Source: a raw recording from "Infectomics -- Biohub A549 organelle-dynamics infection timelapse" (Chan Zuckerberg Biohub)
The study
Live A549 human lung adenocarcinoma cells carrying fluorescent reporters were imaged in 3D over time on Mantis, a combined label-free and light-sheet microscope. One well was left uninfected, one was given dengue virus and one Zika virus (both MOI 5), with 81 fields per well.

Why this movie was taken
It is one of the uninfected control fields (well B2; no virus or vehicle added), recorded for comparison with the infected wells. It was not chosen for what it shows and may be uneventful. Left panel: fluorescence, green = CAAX-mScarlet (plasma membrane), magenta = H2B-IFP (nucleus). Right panel: label-free phase of the same field, one plane. No channel reports infection. 11 frames, 120 min apart, from 5 h to 25 h after the other wells were infected (taking the archive's 'hours post perturbation' as the first frame); 0.260 µm per pixel. Fluorescence is a projection that may not span the cells' whole depth, shown at gamma 0.7 with fixed contrast; the brightest parts can saturate. Bleaching, drift and focus were not corrected. Fields of one well can overlap, so they are not independent replicates.

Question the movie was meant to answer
What do the shape, membrane, nuclei, number and arrangement of uninfected cells do over these 20 h, if anything changes?

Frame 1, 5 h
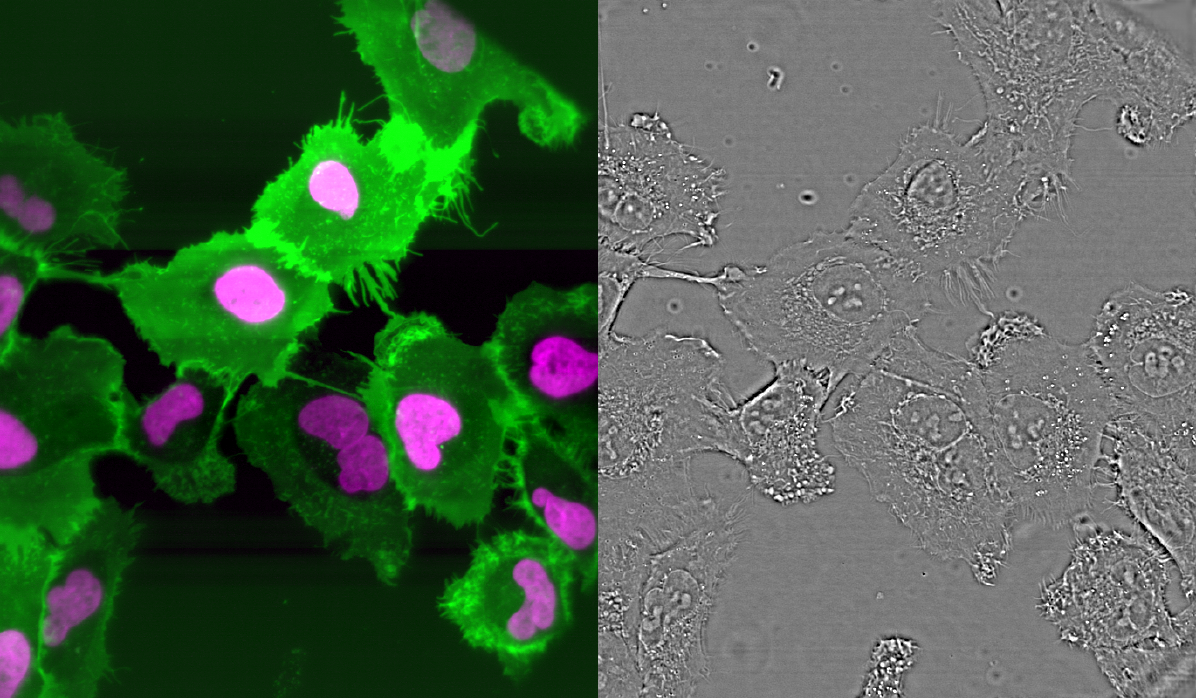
These A549 cells, a tumour line derived from alveolar epithelium, are in interphase and well spread in a loose, sub-confluent sheet, with about a third of the field still bare substrate to move or grow into. CAAX-mScarlet is lipid-anchored to the inner face of the plasma membrane, so it outlines each cell's actin-supported protrusions. H2B-IFP sits in nucleosomes and would reveal chromatin condensing in mitosis or collapsing in death. Neither is visible here: the nuclei are whole and phase shows nucleoli inside them, although the brightest nuclei saturate and hide their chromatin texture.

The cell edges look active. The brightest cell bristles with fine projections that could be filopodia or retraction fibres left as an edge withdrew; a single frame cannot separate them. Curled, folded membrane at a neighbour's margin is probably ruffling, and thin membrane strands link several cells. The intense patches where cells meet probably reflect stacked or folded membrane in projection. Reporter level differs between cells, most likely through uneven expression.

Several nuclei are indented or lobed. Two cells, one below the central pair and one at the upper left edge, each appear to hold two abutting nuclei, as is common in aneuploid tumour lines. Granules, perhaps lipid droplets or endolysosomes, cluster around the nuclei.

With no virus added, the coming frames give the baseline of migration, division and spontaneous death against which infected wells can be judged.

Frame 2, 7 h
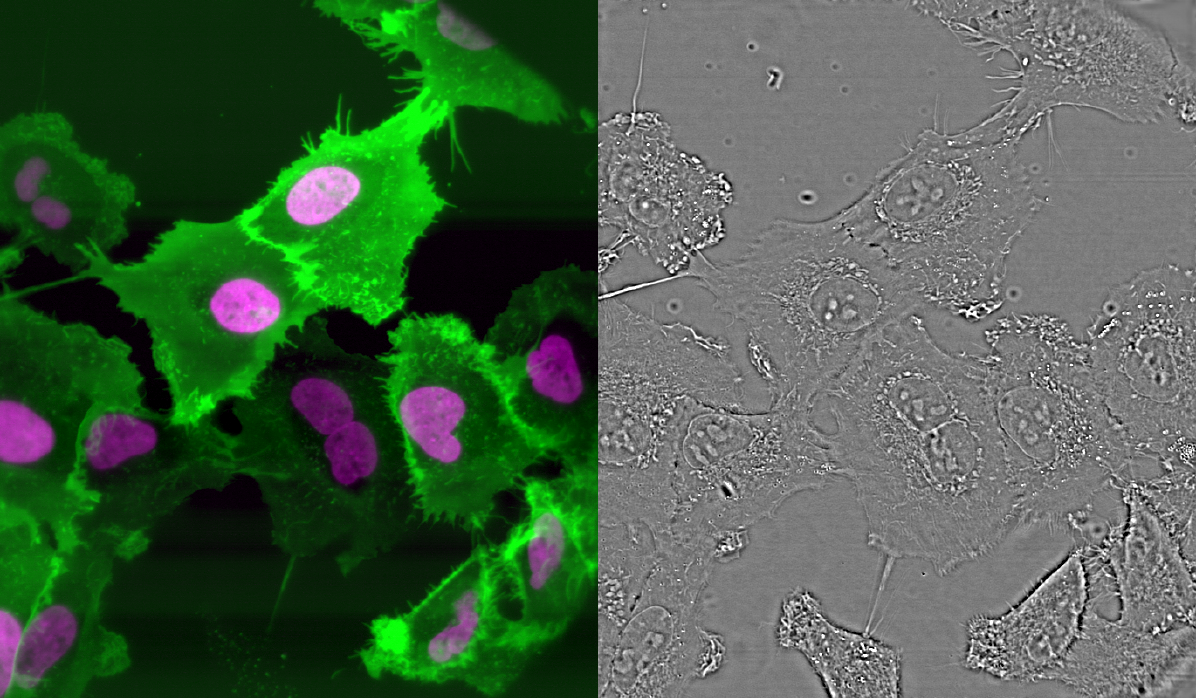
The cells spend these two hours crawling and reshaping: no nucleus condenses into mitotic figures or fragments. The brightest cell has filled its lower fringe with continuous lamella, so those projections apparently guided respreading, whether they began as filopodia or retraction fibres. Its upper margin has drawn into a narrow bridge as the upper neighbour shifts away, suggesting adhesion under tension.

That cell's nucleus has lost its small bulge and covers more area, probably flattened by the spreading cell. Its clearer chromatin texture adds nothing to this, because the H2B signal was saturated two hours earlier.

The compact, granular cell left of the binucleate cell has spread into the gap, bringing neighbours into contact. At the lower right, two cells have narrowed and their membrane brightened, consistent with contraction and thicker or folded edges. Below, a reporter-poor cell, seen in phase but carrying little more than CAAX puncta, has advanced into the bare area and is joined to the binucleate cell by a thin tether. The binucleate cell's two nuclei still abut and travel together, and the upper-left cell now shows its own two nuclei plainly, in one spread body.

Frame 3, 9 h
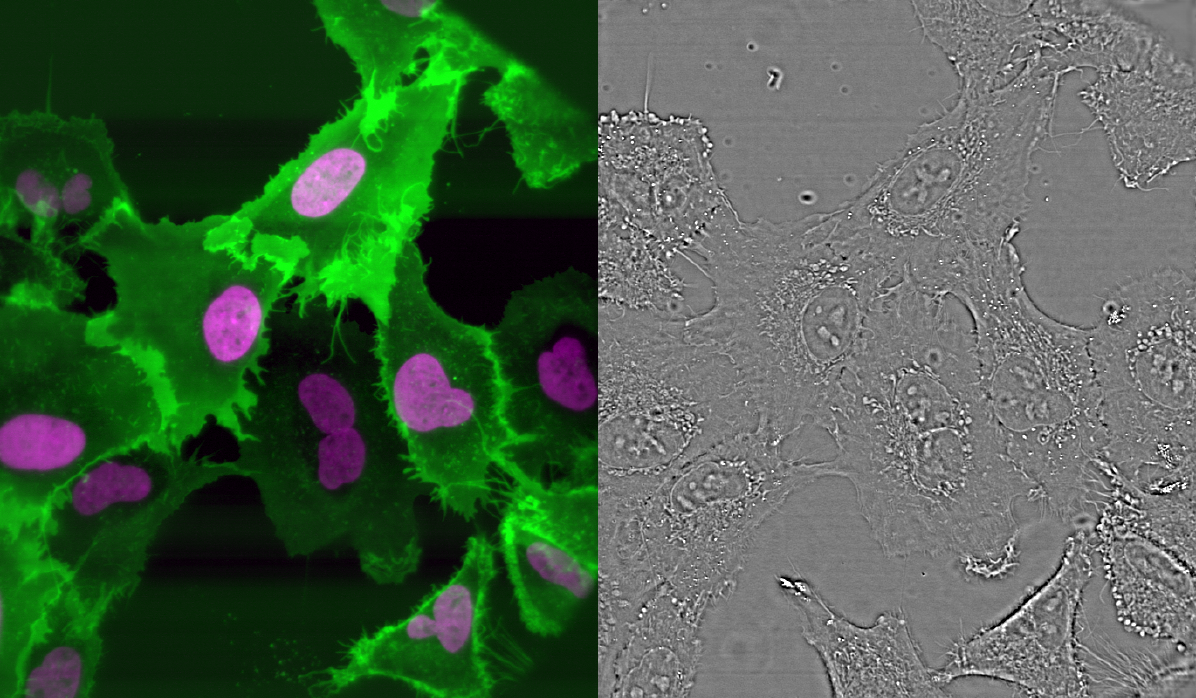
The sheet is knitting together as cells crawl into the remaining gaps, while one cell at the lower-right margin has rounded up. It has pulled back to a compact body, partly outside the field, and left a fan of straight CAAX fibres on the substrate. This suits entry into mitosis, but interphase cells that detach also round and leave such fibres (PMC10165398), and its chromatin is not visible here.

The brightest cell has elongated toward its upper neighbour, broadening the former bridge, while its opposite margin has withdrawn. That margin leaves long, branched strands over the binucleate cell, and here they can be read as probable retraction fibres. The neighbour with the notched nucleus has reached up to meet it.

The central cell now touches its left neighbours. The bright band along one contact is probably overlapping lamellae, with two membranes summed in projection, rather than a mature junction. Its nucleus has turned and lengthened, plausibly as cytoskeletal forces realigned with the new contacts.

The binucleate cell pushes out a ruffled lobe below, and its tether to the reporter-poor cell has thinned to a barely visible strand. Its nuclei remain paired. At the lower right, a small lobe of chromatin stands out beside one cell's main nucleus; it could be a nuclear bleb or a micronucleus, and projection cannot show whether they connect.

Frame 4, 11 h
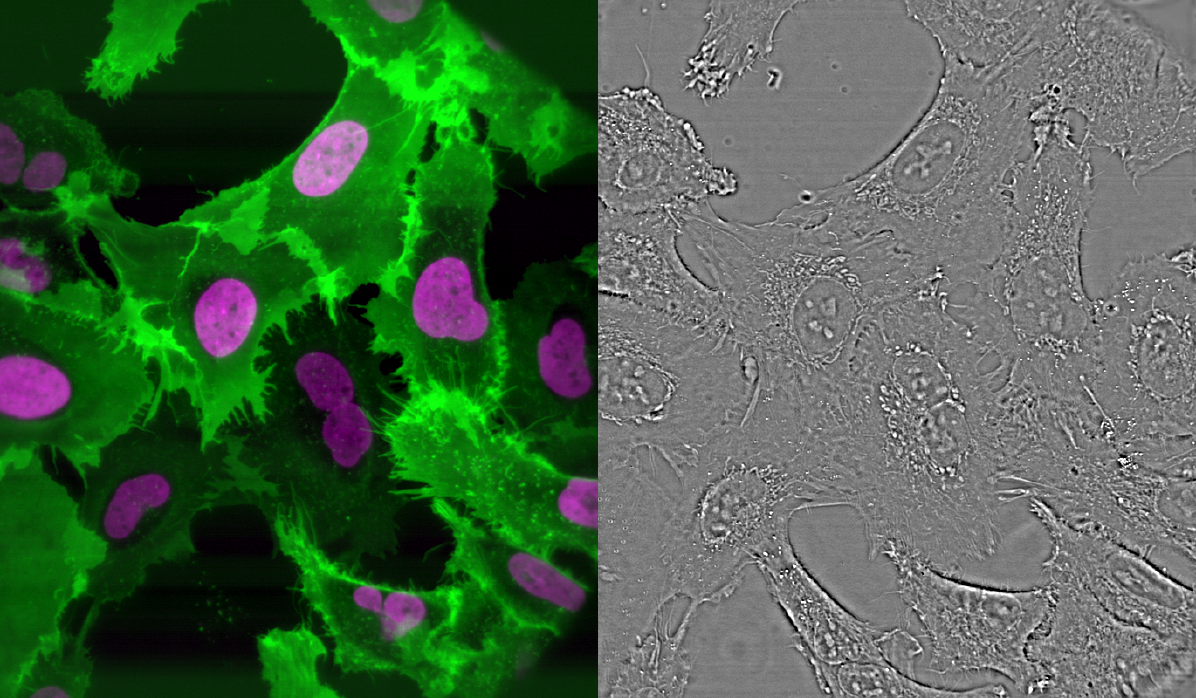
The sheet keeps consolidating, as cells exchange ragged, overlapping edges for longer shared borders, with no mitotic figure or dying nucleus. At the lower-right margin the fan of straight fibres has been replaced by flat, dimly labelled cytoplasm with a faint nucleus at the very edge. A neighbouring field of this well that overlaps this edge shows two nuclei side by side there, where one had been at 7 h, so the rounded cell probably divided.

The brightest cell's thick folds and branched strands over the binucleate cell are largely gone, which supports reading those strands as transient retraction fibres. Its free margin is now a smooth concave arc, probably actin under tension between its adhesions at either end.

The notched-nucleus cell has elongated up this cell's flank, and a narrow serrated line of CAAX signal marks their contact. Its nucleus has moved the same way and its notch is slightly shallower, so the indentation may partly follow cell shape or force.

A spiky, strongly labelled cell has spread in from the lower right to meet the notched-nucleus and binucleate cells. The binucleate cell has withdrawn its ruffled lower lobe, while its nuclei stay paired. The reporter-poor material below now shows two nuclei in phase with almost no H2B signal, so part of the dark space is occupied. A thin strand of chromatin now appears to join the small lobe to its main nucleus.

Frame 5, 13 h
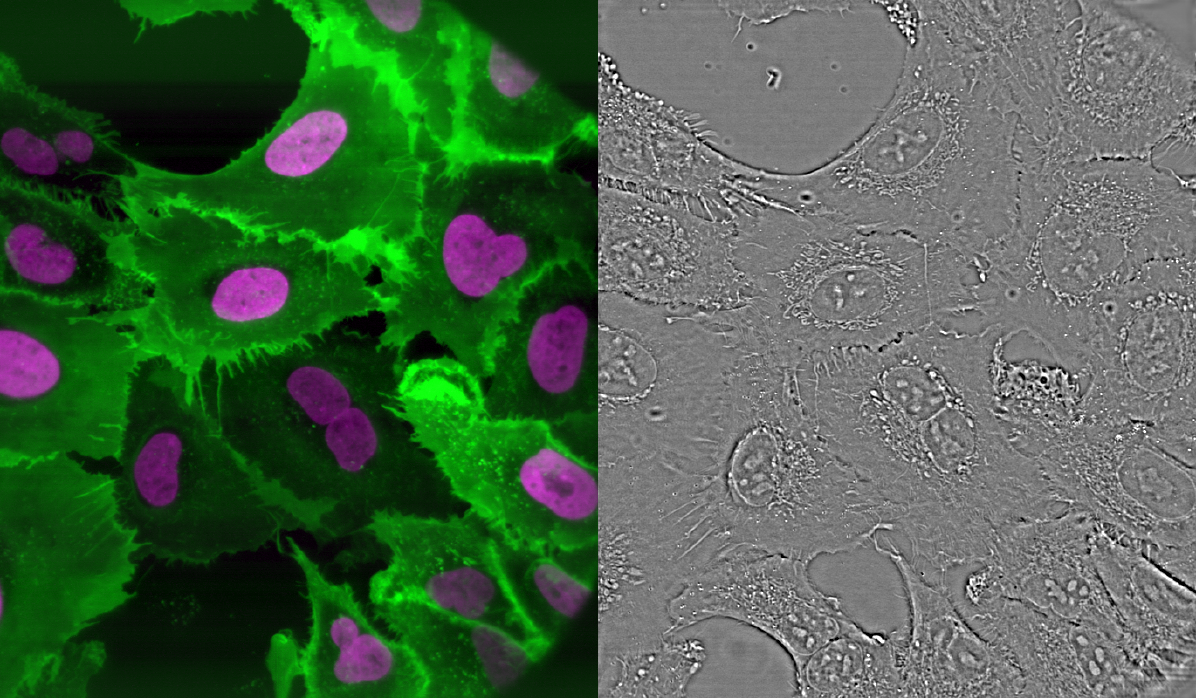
The cells go on closing ranks, filling gaps by spreading and trading overlap for defined borders, without a mitotic figure or dying nucleus in view. The central cell has pulled back its pointed lower lobe, leaving a comb of spikes and long strands over its neighbours, probably retraction fibres. It now lies crosswise, its nucleus turned with it, and a continuous serrated CAAX line separates it from the brightest cell.

The notched-nucleus cell has spread sideways into open substrate. Its nuclear cleft has deepened rather than continuing to flatten, so the notch varies reversibly, plausibly with cytoskeletal forces.

The spiky cell has gathered its tip into a bright crescent that is rough and vesicle-like in phase, probably a dorsal ruffle; macropinocytosis is possible but unproven. The small chromatin lobe now appears continuous with its main nucleus, favouring a bleb.

Near the lower-right edge, two similarly dim nuclei lie in adjoining cells, separated by a CAAX border, on the ground the rounded cell had vacated at 9 h. They are most likely its two daughters, respread and moving into the field, which makes division rather than simple immigration the better reading.

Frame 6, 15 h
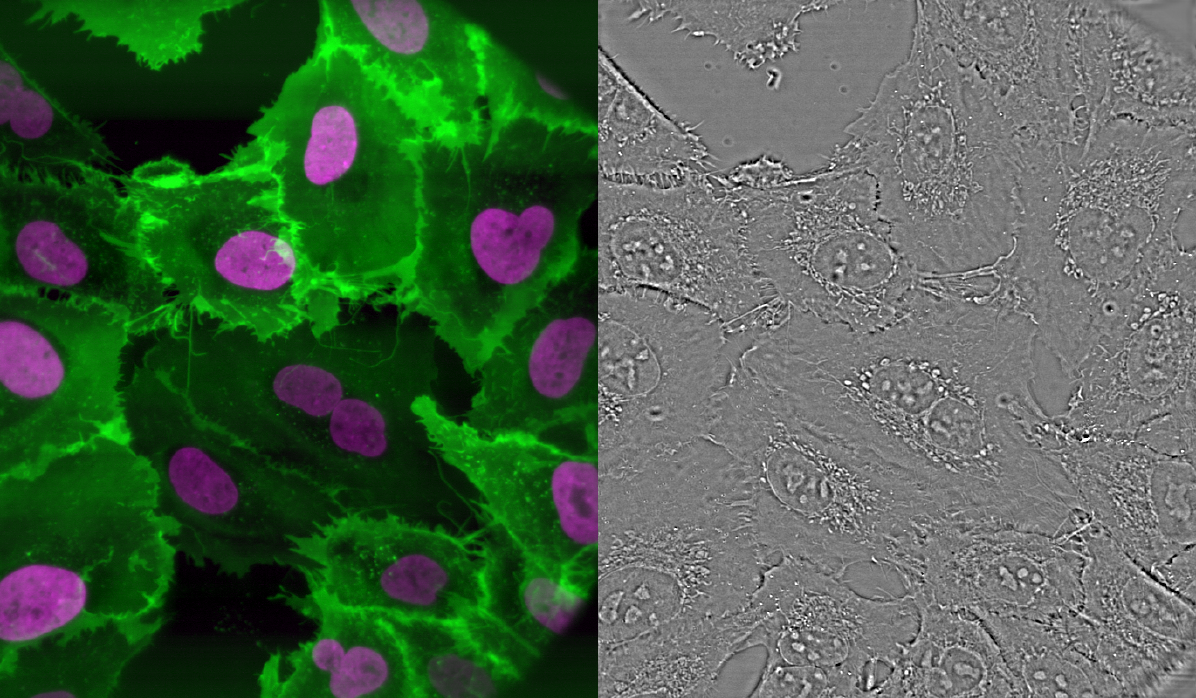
The brightest cell has let go of its long leftward attachment and gathered itself between the central and notched-nucleus cells. Its smooth concave margin is gone, replaced by a spiky edge, and its nucleus has swung upright with the body. This fits the earlier reading of an arc held under tension, with adhesion release probably letting it retract. The central cell now faces the gap directly and carries a closed membrane ring at that edge, rough in phase, probably a circular ruffle.

CAAX signal now overlies one end of the central nucleus, with a curled strand; a neighbour's overlapping protrusion is likely, though a membrane fold is possible. The spiky cell's crescent has vanished and its tip has narrowed and drawn back, consistent with a transient ruffle, and the gap beside it has widened. So consolidation is reversible.

The small chromatin lobe looks rounder, but its H2B signal still runs into the main nucleus without a dark gap, so a bleb or nuclear lobe remains the better reading; projection cannot exclude a micronucleus pressed against it. The binucleate pair stays together, and no nucleus is visibly mitotic or dying.

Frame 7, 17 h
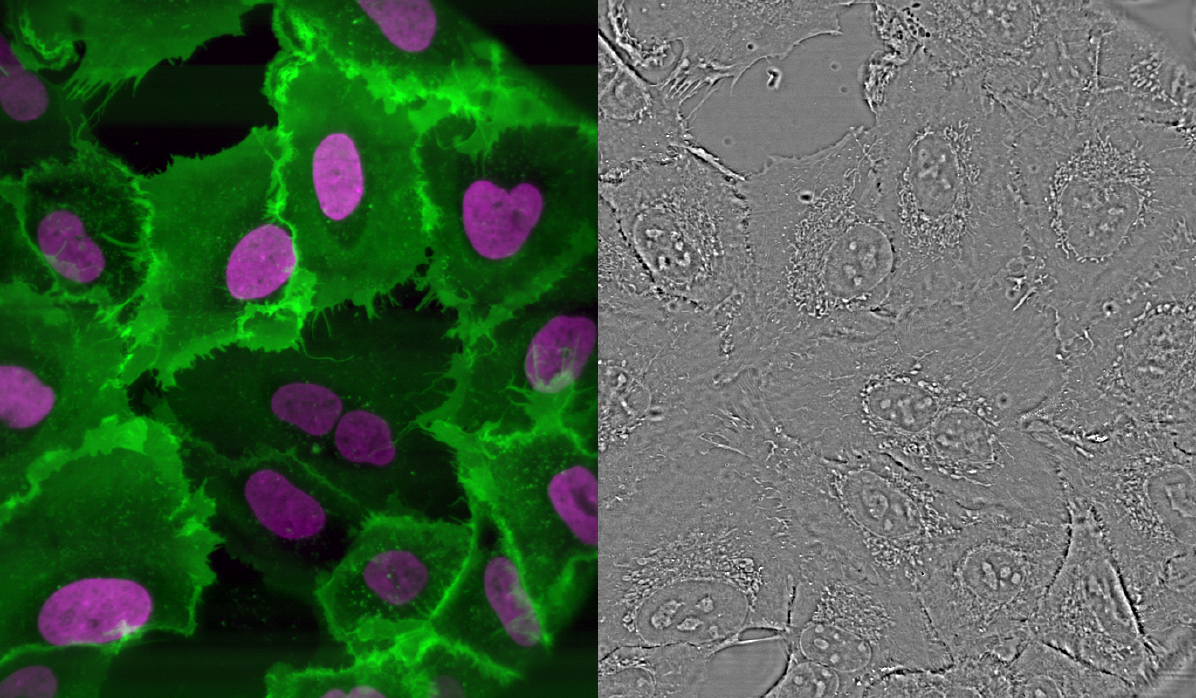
The cells are trading territory: some spread while adjacent ones contract. The central cell has replaced its spiky margins and circular ruffle with broad lamellae, supporting the reading of that ring as a transient ruffle. Its left neighbour has compacted to a brighter rim, and its nucleus, deeply cleft at 13 h and smooth at 15 h, is pinched again. Squeezing as the cell narrows is plausible, but the earlier cleft appeared without such compaction.

The large lower-left cell has advanced toward the weakly labelled cell, the compact granular cell that spread at 7 h, its nucleus shifting and lengthening the same way. The bright band at its upper margin is probably overlap with its neighbour. The weakly labelled cell's nucleus has moved about 20 µm away from that front, but whether it was pushed or crawled is unclear. A thin CAAX line marks its border with the binucleate cell.

The paired nuclei show a slim gap for the first time, yet share a perinuclear granule zone in phase, so they probably remain in one cell. The nucleus with the small lobe has largely left the field, leaving bleb versus micronucleus unresolved. No nucleus is visibly mitotic or dying.

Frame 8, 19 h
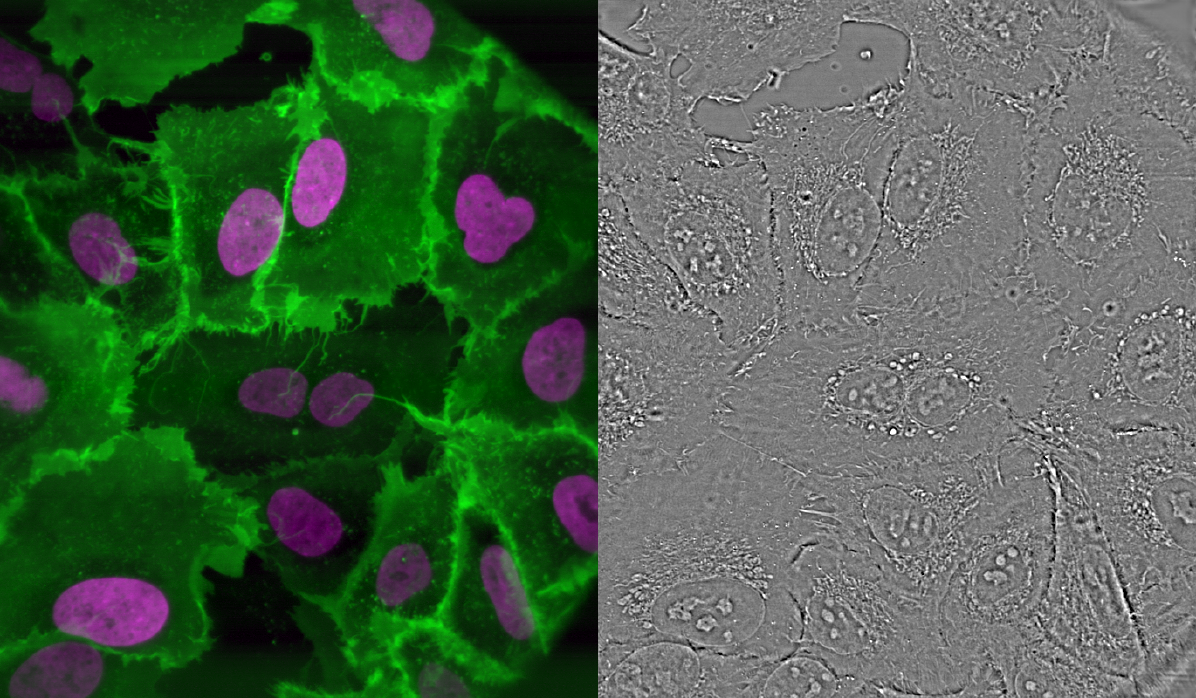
The sheet is sorting into neater territories. The central cell has drawn in its broad lower lamella, reached up into the open gap and become blocky, with a straight CAAX line replacing the ragged overlap with its left neighbour. The brightest cell's nucleus has tilted and moved against the shared border, almost touching the central nucleus, so both probably respond to the same rearrangement of forces. The gap above persists but has shifted and shrunk, as one side advances and the other withdraws.

The left neighbour has respread and its nucleus has lost its pinch, which fits reversible squeezing. The notched nucleus, by contrast, is more deeply lobed.

The binucleate cell's nuclei now lie side by side with a clearer gap, still inside one ring of granules and without a CAAX border between them. Long strands from neighbours cross both nuclei; they may be retraction fibres or exploratory protrusions, above or below the cell. The weakly labelled cell's nucleus and that of the lower-left cell have both shifted a few micrometres the same way, about 55 µm apart as before, so one is no longer drawing away from the other. No nucleus is visibly mitotic or dying.

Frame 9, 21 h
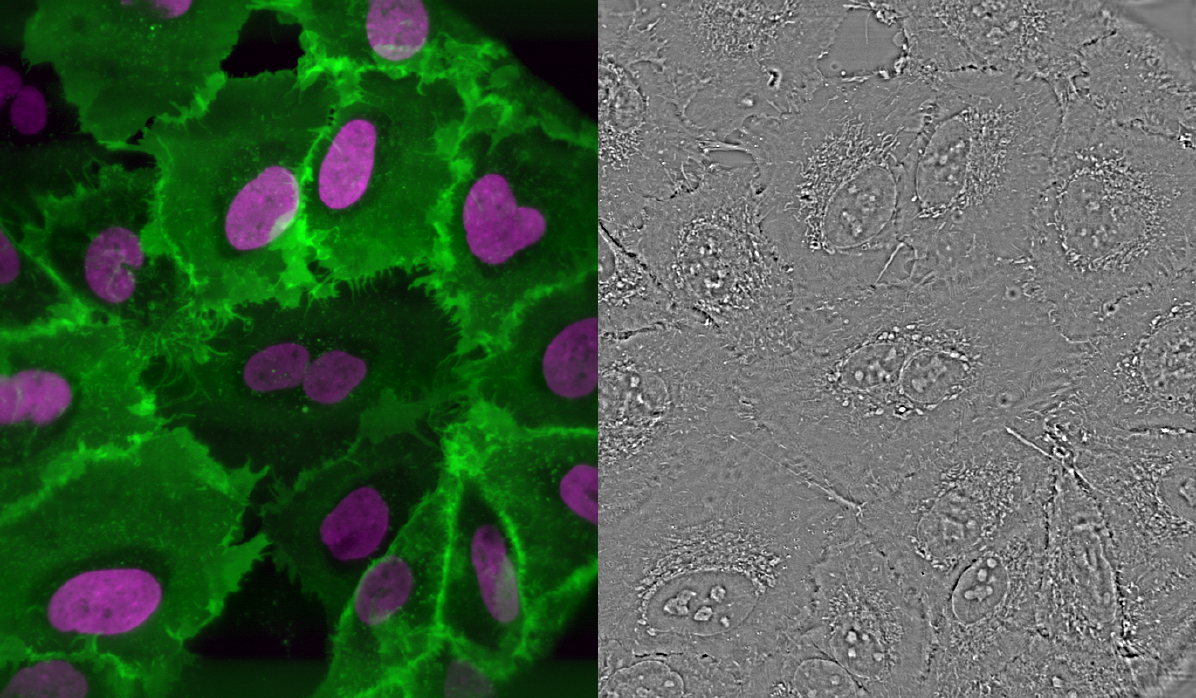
The cells reopen borders that had just straightened while closing more of the remaining substrate. The central cell has spread upward until little gap remains beside its upper-left neighbour, and its straight line with the left neighbour has become ragged. Tangled strands between the left neighbour and the binucleate cell are probably retraction fibres or fine protrusions. The left nucleus is indented again in H2B, though the dent is less obvious in phase.

The two bright nuclei have separated slightly, weakening the idea that one force holds them at their border. CAAX signal now overlies the central nucleus's edge, probably a neighbour's lamella or a membrane fold.

The binucleate pair has closed its gap, and the strands across it have gone, so both were transient. The upper-left cell also keeps its two nuclei side by side. The weakly labelled cell's nucleus has drawn away from the lower-left cell, to about 68 µm. In the dark space between them, phase still shows the reporter-poor cell, with nucleoli and granules but little more than faint CAAX puncta, so fluorescence alone undercounts cells and overstates open substrate. No nucleus is visibly mitotic or dying.

